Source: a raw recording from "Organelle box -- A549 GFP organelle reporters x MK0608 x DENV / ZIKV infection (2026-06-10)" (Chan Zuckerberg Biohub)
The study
Live A549 human lung adenocarcinoma cells carrying one GFP organelle marker and one mCherry virus reporter are imaged with or without dengue or Zika virus, and with MK-0608, a chemical inhibitor of viral genome replication, or its solvent DMSO. Movies with this marker cover uninfected and dengue-infected wells, each with drug or DMSO.

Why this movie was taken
It is one of 15 fields from well D3 (dengue virus plus 30 uM MK-0608), recorded as part of the set and not chosen for what it shows. Top left: GFP-G3BP1, a stress granule marker (maximum projection, possibly not the cells' whole depth). Top right: label-free phase, one plane. Bottom left: mCherry reporter pAL40, a dengue infection sensor; from general knowledge, such sensors are anchored in the endoplasmic reticulum and move into the nucleus once cut by the viral protease. Bottom right: merge, GFP green, mCherry magenta. Spinning-disk confocal, 0.352 µm per pixel, gamma 0.7, fixed contrast; bright parts can saturate. Four frames, at 0, 6, 12 and 18 h after the first; filming began a few hours after virus was added. Virus dose and time of drug addition are not given. Cells can move, divide or detach unseen between frames; bleaching, drift and focus are uncorrected.

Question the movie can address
In virus-exposed, drug-treated cells, do the distributions of G3BP1 and the sensor change over 18 h, and in which cells?

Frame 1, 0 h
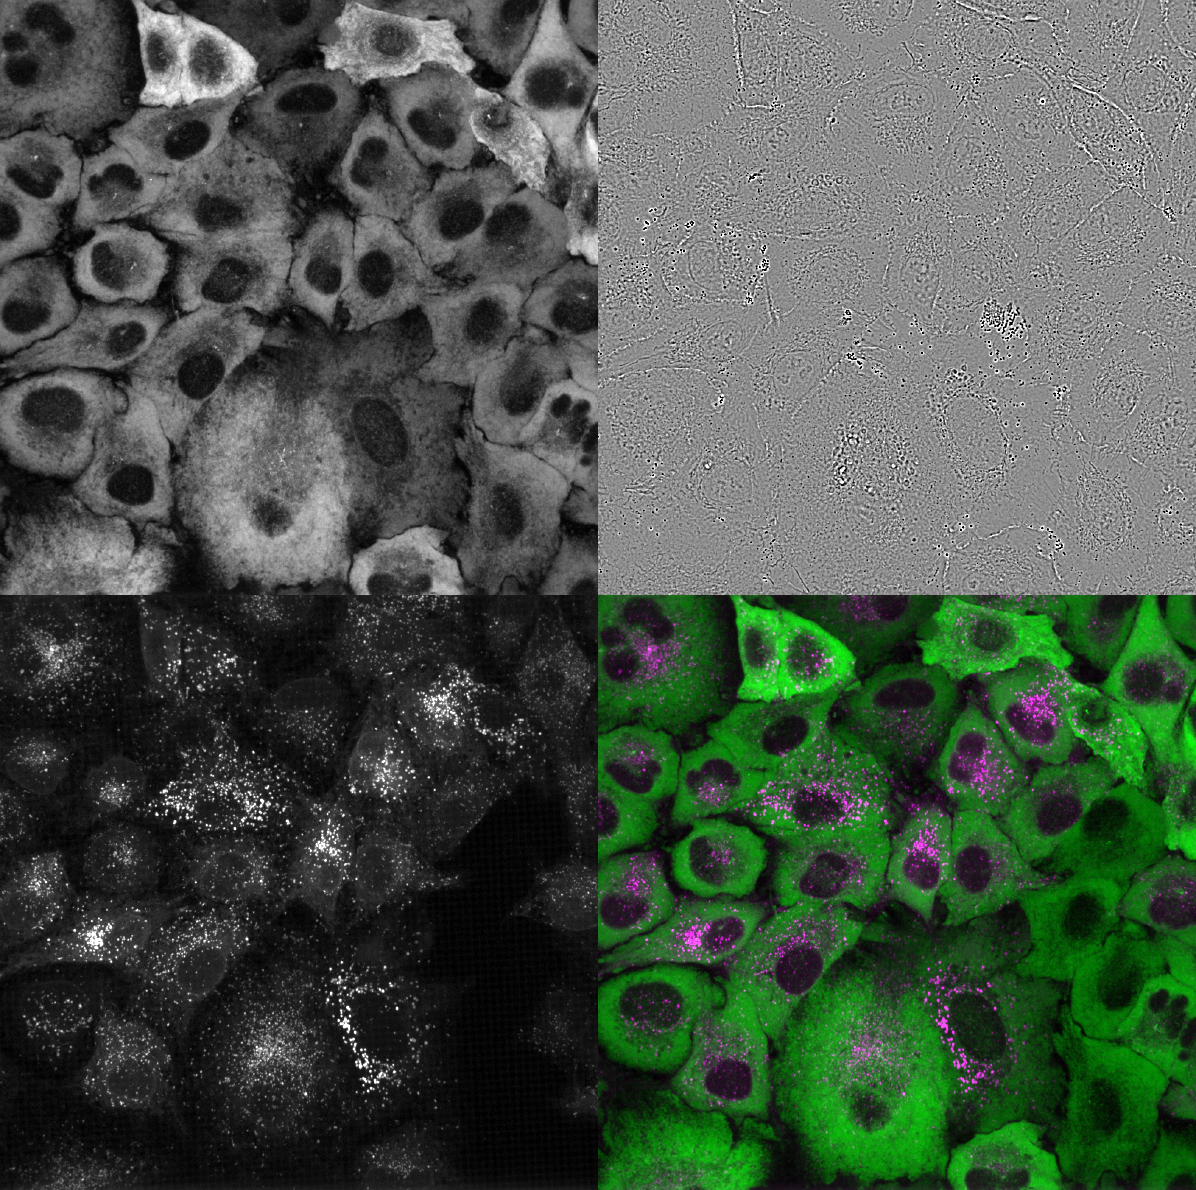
These A549 epithelial cells carry two reporters of viral infection and the host's response to it. G3BP1 is an RNA-binding protein that is normally dispersed in the cytosol. When translation initiation stalls, for example after double-stranded RNA activates PKR, it condenses with untranslated mRNA into stress granules. Dengue translates its genome at the ER, where its NS2B-3 protease should cut the sensor and release mCherry to the nucleus. With a similar sensor, nuclear signal first rose about 8 h after dengue infection (PMC9640912). MK-0608, a nucleoside inhibitor of the viral polymerase, should block genome copying but not entry or the first translation, so any protease should stay scarce.

A few hours after virus was added, the cells look unstressed by the G3BP1 criterion: it fills the cytoplasm smoothly and is largely excluded from nuclei, with only fine specks in a few cells, including the very large one, and no clear stress granules. Its level varies between cells, probably reflecting expression. The sensor sits in bright perinuclear puncta over a fainter haze that rims several nuclei, as expected if the haze is the intact, ER-anchored pool continuous with the nuclear envelope. The puncta may be lysosomes, where mCherry resists acid (PMC3931630), or aggregates; uninfected cells have them too, so infection did not cause them. No nucleus stands out as sensor-filled, so cleavage is not evident. Several cells have little or no sensor, so they cannot report infection. Which cells took up virus is unknown.

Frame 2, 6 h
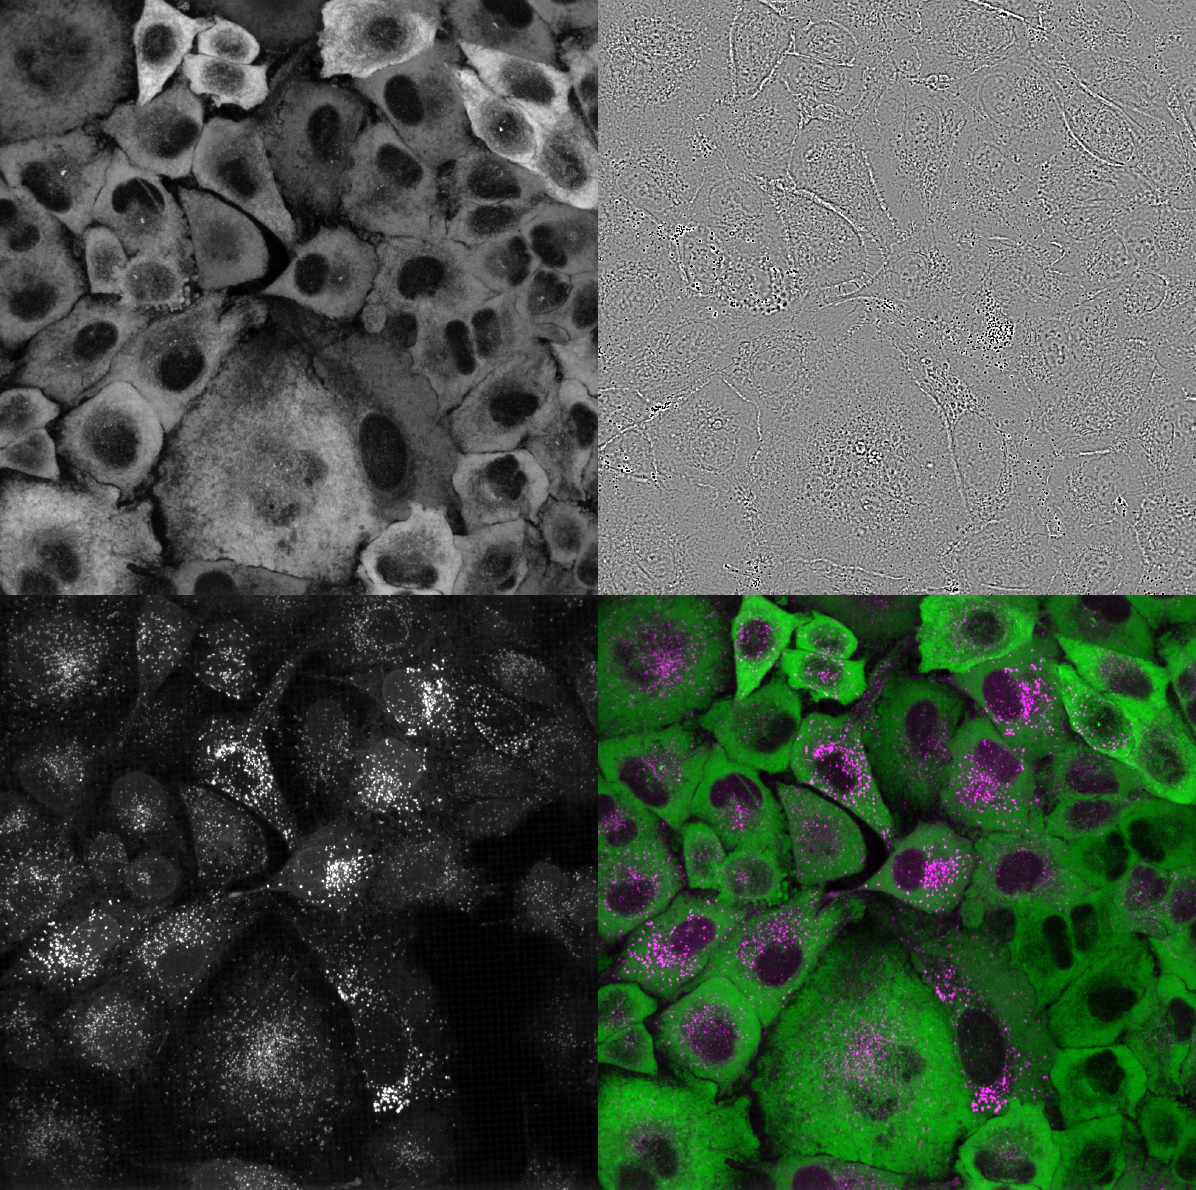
The cells are migrating and probably dividing, with neither a stress granule response nor clear sensor cleavage. Small, closely paired cells have appeared, such as the strongly G3BP1-expressing group where two nuclei are now three. These are probably new daughters, although no mitosis was captured. In some of them G3BP1 looks less excluded from the nucleus, probably because rounded cells project cytosol over it.

G3BP1 otherwise stays diffuse, with a few isolated specks. This shows no granule-forming stress, but not that translation is normal: dengue can repress host translation while suppressing stress granules (PMC5225315). Brief granules could also come and go within 6 h.

Sensor puncta persist but move: in the cell beside the giant one, they shift from flanking the nucleus to clusters near its two ends. This fits transported endolysosomes somewhat better than fixed aggregates, though the cell's reshaping could also carry them. Faint haze lies over some nuclei, but nuclear signal still roughly equals that of the surrounding cytoplasm, as in uninfected wells; at most one nucleus may be starting to fill. In dengue wells given solvent instead of drug, about half of the nuclei already hold released sensor at this age. The quiet here therefore fits MK-0608 holding protease below what the sensor can report, rather than a sensor that is slow to respond, though a lower effective dose of virus in this well would look the same.

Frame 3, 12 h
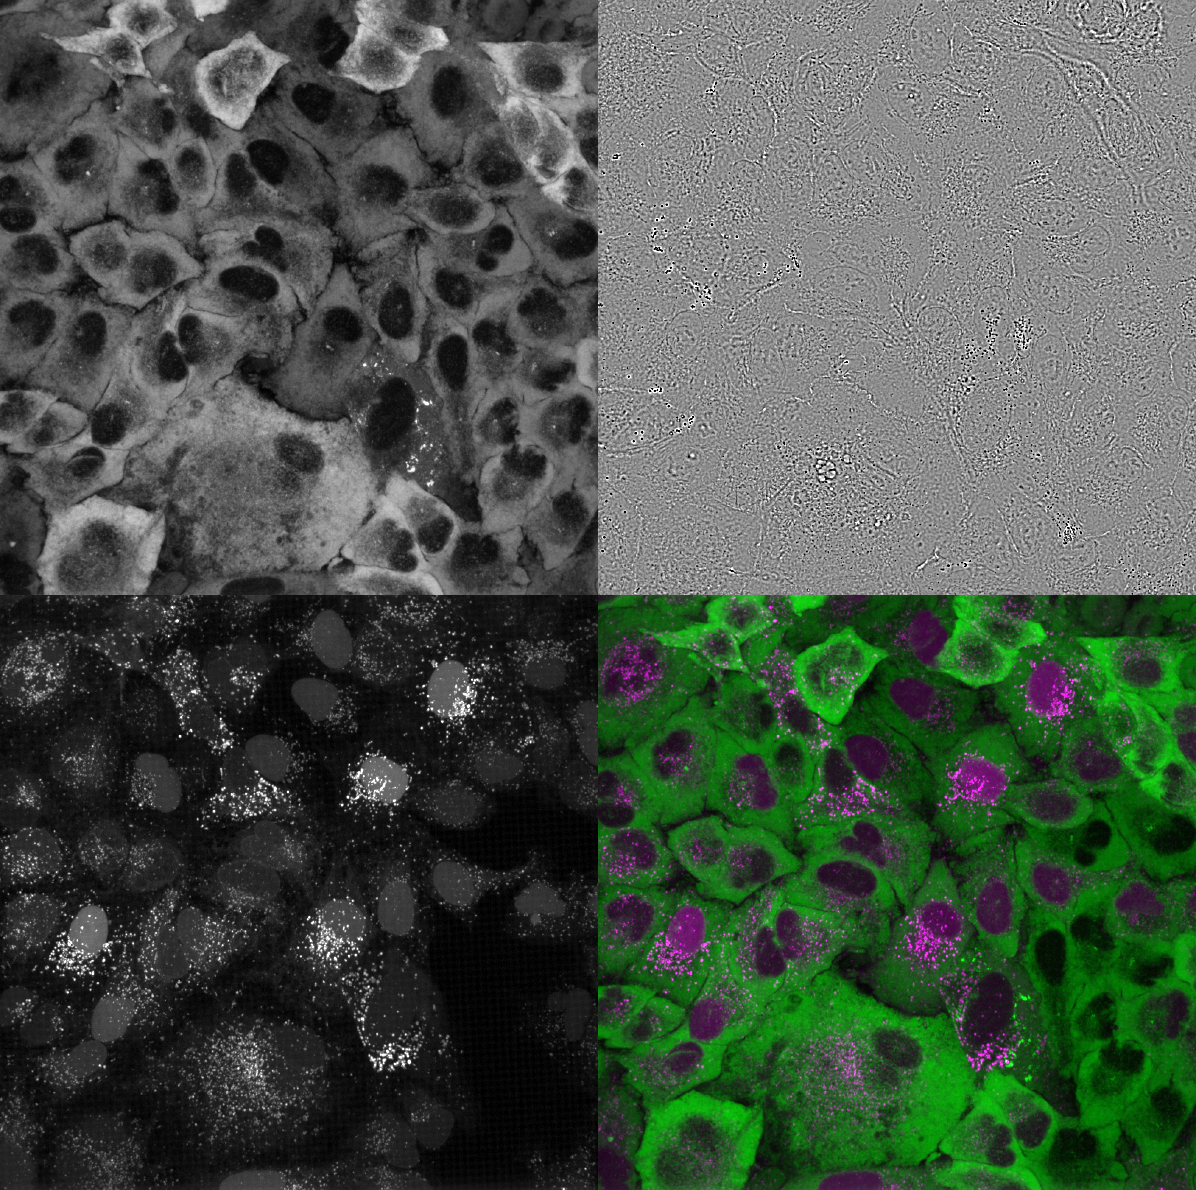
The sensor has now moved into nuclei in many cells, most strongly in four or five, where mCherry fills the whole nucleus while perinuclear puncta remain. About a third of measurable nuclei are at least twice as bright as their surroundings. Viral protease is the likely cause: in uninfected wells, with or without MK-0608, nuclei stay unfilled at this age, so leak or slow non-viral cleavage is a poor explanation. Viral protein is therefore probably accumulating despite MK-0608, through incomplete inhibition, late drug addition or translation of incoming genomes. Dengue wells given solvent are further along, with most nuclei filled, so the drug seems to delay the process rather than abolish it. The persisting puncta are probably a pool the protease cannot reach.

Separately, the cell beside the giant one has condensed G3BP1 into bright, irregular cytoplasmic granules, largely distinct from its sensor puncta. Its translation initiation has probably stalled, perhaps through PKR sensing viral RNA, although its nucleus holds only modest sensor. The cells with the brightest nuclei keep G3BP1 diffuse, so sensor brightness does not predict granules here. Dengue is known to suppress stress granules (PMC5225315), but low dsRNA would also fit.

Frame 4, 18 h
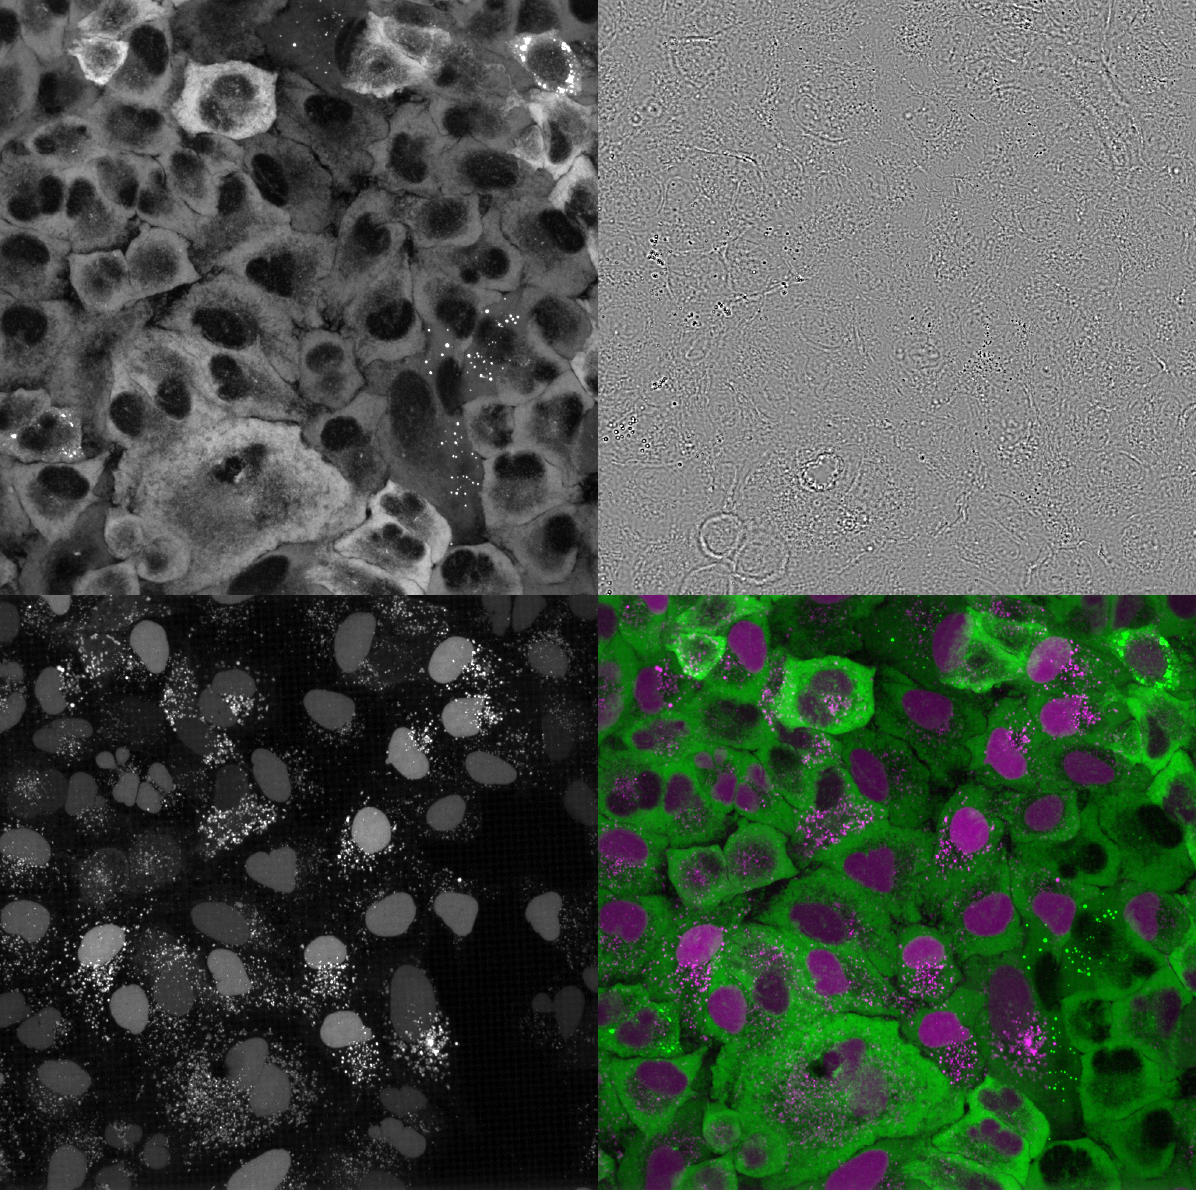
The sensor keeps moving into nuclei, now in most of the cells that carry it. Median nuclear signal has roughly doubled since 12 h while the haze around nuclei has fallen by about a third, as expected if the ER-anchored pool is being cut and its mCherry imported. Nuclear brightness forms a continuum, and the brightest nuclei tend to lie beside abundant puncta, so brightness probably tracks sensor expression as well as protease. Some sensor-positive cells have not switched: a closely paired couple of small cells and a strong G3BP1 expressor keep cytoplasmic haze and unfilled nuclei. They may be uninfected, or infected later. Uninfected wells still show no filling, which makes widespread infection despite MK-0608 the best explanation.

G3BP1 condensation remains restricted to a few cells, but has appeared in new ones: a strong expressor with granules ringing its nucleus, a small cell near the giant's opposite side, and a pale cell with a few small granules. These have moderately filled nuclei, while the brightest nuclei still sit in cells with diffuse G3BP1. Beside the giant cell, granules are now rounder and lie farther from the nucleus they surrounded, in pale cytoplasm that also abuts a sensor-negative nucleus; they may have remodelled, or dissolved and re-formed, and many may belong to that neighbour. Uninfected wells show no such granules and solvent-treated dengue wells show many more, so the response is probably virus-driven and held back by the drug. Stress remains a minority response that does not scale with sensor brightness.

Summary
When dengue RNA is translated at the ER, its protease should cut the sensor and free mCherry to enter nuclei. Separately, G3BP1 condenses with untranslated mRNA when translation initiation stalls. MK-0608 should limit both by blocking genome copying.

At 0 h, G3BP1 was diffuse in the cytoplasm. The sensor lay in perinuclear puncta, possibly lysosomes or aggregates, over a haze rimming nuclei that is probably the ER-anchored pool. At 6 h, the cells had migrated and closely paired small cells suggested division, but neither reporter had clearly switched. By 12 h, mCherry filled about a third of nuclei, brightest in four or five, and the cell beside the giant one held irregular G3BP1 granules. By 18 h, most sensor-positive nuclei were filled and the haze had dimmed, while puncta persisted. Granules had appeared in a few more cells, but most kept G3BP1 diffuse. The population became more crowded, so widespread sensor relocation accompanied continued growth rather than obvious mass death.

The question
Largely answered. Both distributions change. The sensor becomes nuclear in about a third of measurable nuclei by 12 h and in most sensor-positive cells by 18 h, against none at 0 h and at most one at 6 h. G3BP1 condenses in one evident cell at 12 h and in a small minority at 18 h. The brightest sensor nuclei lie in cells with diffuse G3BP1, so granules do not scale with sensor brightness.

Other wells of the set give the comparison. Uninfected fields, with or without drug, show neither lasting nuclear filling nor granules, so both responses are probably viral. Dengue fields given solvent fill about half of their nuclei by 6 h and most by 12 h, and form many more granules. MK-0608 therefore appears to delay the sensor by about 6 h and to reduce granules, without preventing either. Each condition is one well with one or two fields checked, so differences in virus dose or cell density are not excluded. Viral RNA was not measured, and six-hour gaps prevent tracking most cells or catching brief granules.

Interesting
1. Many 18 h granules beside the giant cell lie in pale cytoplasm next to a nucleus that lacks mCherry. Cells without sensor may be stressed, perhaps infected but unable to report it. Confidence is low because cell borders overlap; dsRNA and viral-protein staining with a membrane marker would test it.

2. Granules may follow sensor cleavage rather than being independent of it. In solvent-treated dengue wells, nuclei fill by 6 h, and granules appear in a few cells at 12 h and, in one field, in many at 18 h; the drug-treated field looks like an earlier stage of that sequence (moderate confidence). Against a strict order, another field of this drug-treated well already has one granule-bearing cell at 0 h. Following single cells every few minutes for longer would test it.

3. Several cells have lobed or multiple nuclei, already at 0 h, and at 18 h one cluster of small nuclear bodies fills with mCherry. The filling suggests they retain import, and hence intact envelopes (moderate confidence). Uninfected, solvent-treated cells also have lobed and multiple nuclei, so neither virus nor drug is needed; failed divisions in this aneuploid line could produce them. DNA and lamin staining plus minute-scale imaging would test this.

